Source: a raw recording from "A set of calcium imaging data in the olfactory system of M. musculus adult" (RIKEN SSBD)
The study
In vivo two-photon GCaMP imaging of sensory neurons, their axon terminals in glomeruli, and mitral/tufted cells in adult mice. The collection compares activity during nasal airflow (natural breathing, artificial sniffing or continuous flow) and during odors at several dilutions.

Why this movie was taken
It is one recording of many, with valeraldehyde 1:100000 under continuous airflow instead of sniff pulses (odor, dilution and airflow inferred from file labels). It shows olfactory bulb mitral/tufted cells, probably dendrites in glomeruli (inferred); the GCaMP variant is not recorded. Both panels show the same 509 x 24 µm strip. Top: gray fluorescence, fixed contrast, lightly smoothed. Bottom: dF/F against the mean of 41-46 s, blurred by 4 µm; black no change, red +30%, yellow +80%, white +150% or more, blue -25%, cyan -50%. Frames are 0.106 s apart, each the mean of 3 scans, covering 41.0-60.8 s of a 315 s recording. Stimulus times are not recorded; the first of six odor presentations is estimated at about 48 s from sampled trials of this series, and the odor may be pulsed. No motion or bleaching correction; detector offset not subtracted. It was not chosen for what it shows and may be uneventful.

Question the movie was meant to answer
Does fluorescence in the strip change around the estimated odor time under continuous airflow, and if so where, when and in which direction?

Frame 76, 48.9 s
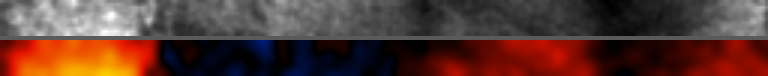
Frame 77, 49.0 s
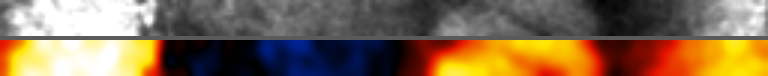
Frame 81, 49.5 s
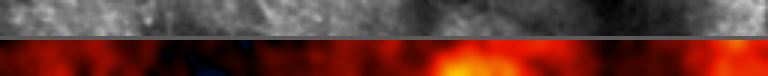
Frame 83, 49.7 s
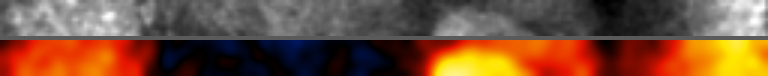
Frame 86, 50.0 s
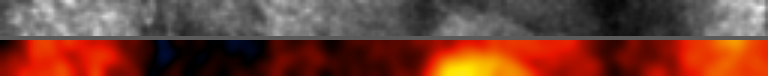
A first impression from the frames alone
Strong weakening of the second volley in one glomerulus but not in others. Seen: the near-end peak falls from about +130% to about +55%, while the core again reaches about +100% and the far patch about +80%. Each patch is compared with itself, so the unsubtracted offset should not create the difference, and indicator saturation would understate the near-end loss. Established: glutamate input to different glomeruli can adapt or facilitate differently across inhalations. Inference: the strongest and steepest responder may adapt most through receptor-neuron adaptation, presynaptic inhibition or synaptic depression, changing the odor pattern within a second.

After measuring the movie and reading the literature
One patch's second odor response shrinks most
In a single double response of a mouse olfactory bulb, one of three responding patches of nerve-cell dendrites answered the second burst less than half as strongly as the first while the others kept most of theirs; whether this is adaptation of that patch or a weaker second whiff is untested.

What cannot be tested comes first. The finding's own test, repetition over presentations, cannot be run: this excerpt holds one doublet, and no other movie is available. Odor and breathing were not recorded. So nothing here shows a stable property of a glomerulus, or a mechanism.

What is seen is one event between about 48.9 and 50.3 s. In 1 of 3 responding patches the second burst falls below half of the first. The near end goes from +134% to +56% (ratio 0.42), the dim neuropil's core from +101% to +99% and its upper strip from +77% to +59%, and the far patch from +90% to +81%. The first reader's numbers are right. Measurement noise puts the near ratio at 0.37-0.46, below every other region, and all halves of the patch agree.

Processing could have distorted this, so I tested it. Slow calcium decay lets the core's second burst ride on the first; deconvolution brings the core to 0.77-1.01, the far patch to 0.78-0.90 and the upper strip to 0.59-0.70, against 0.42-0.46 for the near end. Averaging over 0.106 s can make two equal fast bursts look like 0.68, but not 0.42. It could, however, produce the smaller differences among the other regions, so I make no claim about those. Gray clipping has the wrong sign, offset cancels, and sideways movement is absent.

Several measurements limit the interpretation. Uncorrected areas are 1.14 for the core and 1.01 for the far patch, so I withdraw the statement that every region weakens. Response strength does not set the ratio: near and dim pixels with similar first peaks differ, and stronger near pixels fall slightly less. The near patch's lead, 10-40 ms, is finer than a frame.

Adaptation or inhibition specific to that patch is the likeliest cause (about 50%). A weaker second whiff, read near threshold, is the main rival (about 33%), and random variation cannot be judged from one event.

The kind of result is known. Moran and colleagues report adapting, facilitating and suppressive signals across inhalations that differ between glomeruli and are mirrored in mitral/tufted calcium, with the most sensitive glomerulus adapting more in one example (PMC8059884). Blocking ionotropic glutamate receptors reduces such adaptation (PMC8578712). All that is left as new is the inferred continuous airflow. The source paper was not found, so it may already plot this trace. The deciding check is the same ratio over all six presentations with an odor and breathing record.

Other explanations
1. A weaker or differently timed second whiff read through different dose-response curves. For: neither odor nor breathing is recorded. Against: if the second input were 85%, power-law exponents of about 5 (near), 2 (upper dim) and 1 (far) would be needed, though a threshold could supply this. About 33%.
2. Random variation between bursts or presentations. For: n = 1. Against: uniform across the patch. Cannot be tested. About 12%.
3. Calcium summation or decay. Reduces the contrast with the core (0.98 to 0.77-1.01) and upper dim strip but does not remove it. About 2% as the main cause.
4. Processing: 106 ms averaging, blur, display, offset, movement. Averaging can move a ratio to 0.68, not 0.42; axial movement not directly excluded but the middle strip is steady. About 3%.
5. Indicator nonlinearity, variant unknown, may exaggerate a modest drop in any of these.

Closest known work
NEAREST, passages opened: PMC8059884 (Moran et al. 2021; figures not seen). Same: successive odor inhalations give adapting, facilitating or suppressive signals that differ between glomeruli, mirrored in mitral/tufted calcium; adaptation is commoner than facilitation; in an awake example the most sensitive glomerulus adapts more at high concentration while others facilitate. Differs: known inhalations, longer trains, mainly glutamate sensor. Left as new: only that it is seen in one doublet under inferred continuous airflow.
PMC8578712 (passages opened): GABA-B block raises gain without changing inhalation-linked dynamics; blocking ionotropic glutamate receptors reduces adaptation.
PMC6397952 (passages opened): some mitral/tufted units encode concentration change between inhalations; supports rival 1; spikes.
PMC8127944 (passages opened): mitral/tufted glomeruli follow plume fluctuations, strongest responders best; different stimulus.
PMC6597857, PMC11908152: only the openings shown by search.

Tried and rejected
Measurements against my reading, or dropped:
- 'Every region weakens': withdrawn. Core and far peak intervals reach or approach 1 (0.85-1.11, 0.81-0.97), their uncorrected area ratios are 1.14 and 1.01, and averaging alone moves equal bursts by 0.68-1.47.
- Upper dim strip also falls, to 0.59-0.70 after deconvolution, which narrows the contrast.
- 'Strongest pixels adapt most': pooled rho -0.40 comes from the difference between patches; within patches +0.24 near, +0.41 dim, -0.28 far, on blurred pixels.
- Gray-panel ratio: clipped at frame 77.
- Middle strip as breathing trace: peaks at 1.07 and 1.69 Hz, correlation with other patches at most 0.2; cannot date inhalations.
- Sideways movement: none found; positive control passed for 1-2 px, though the first estimator under-read shifts by about half.

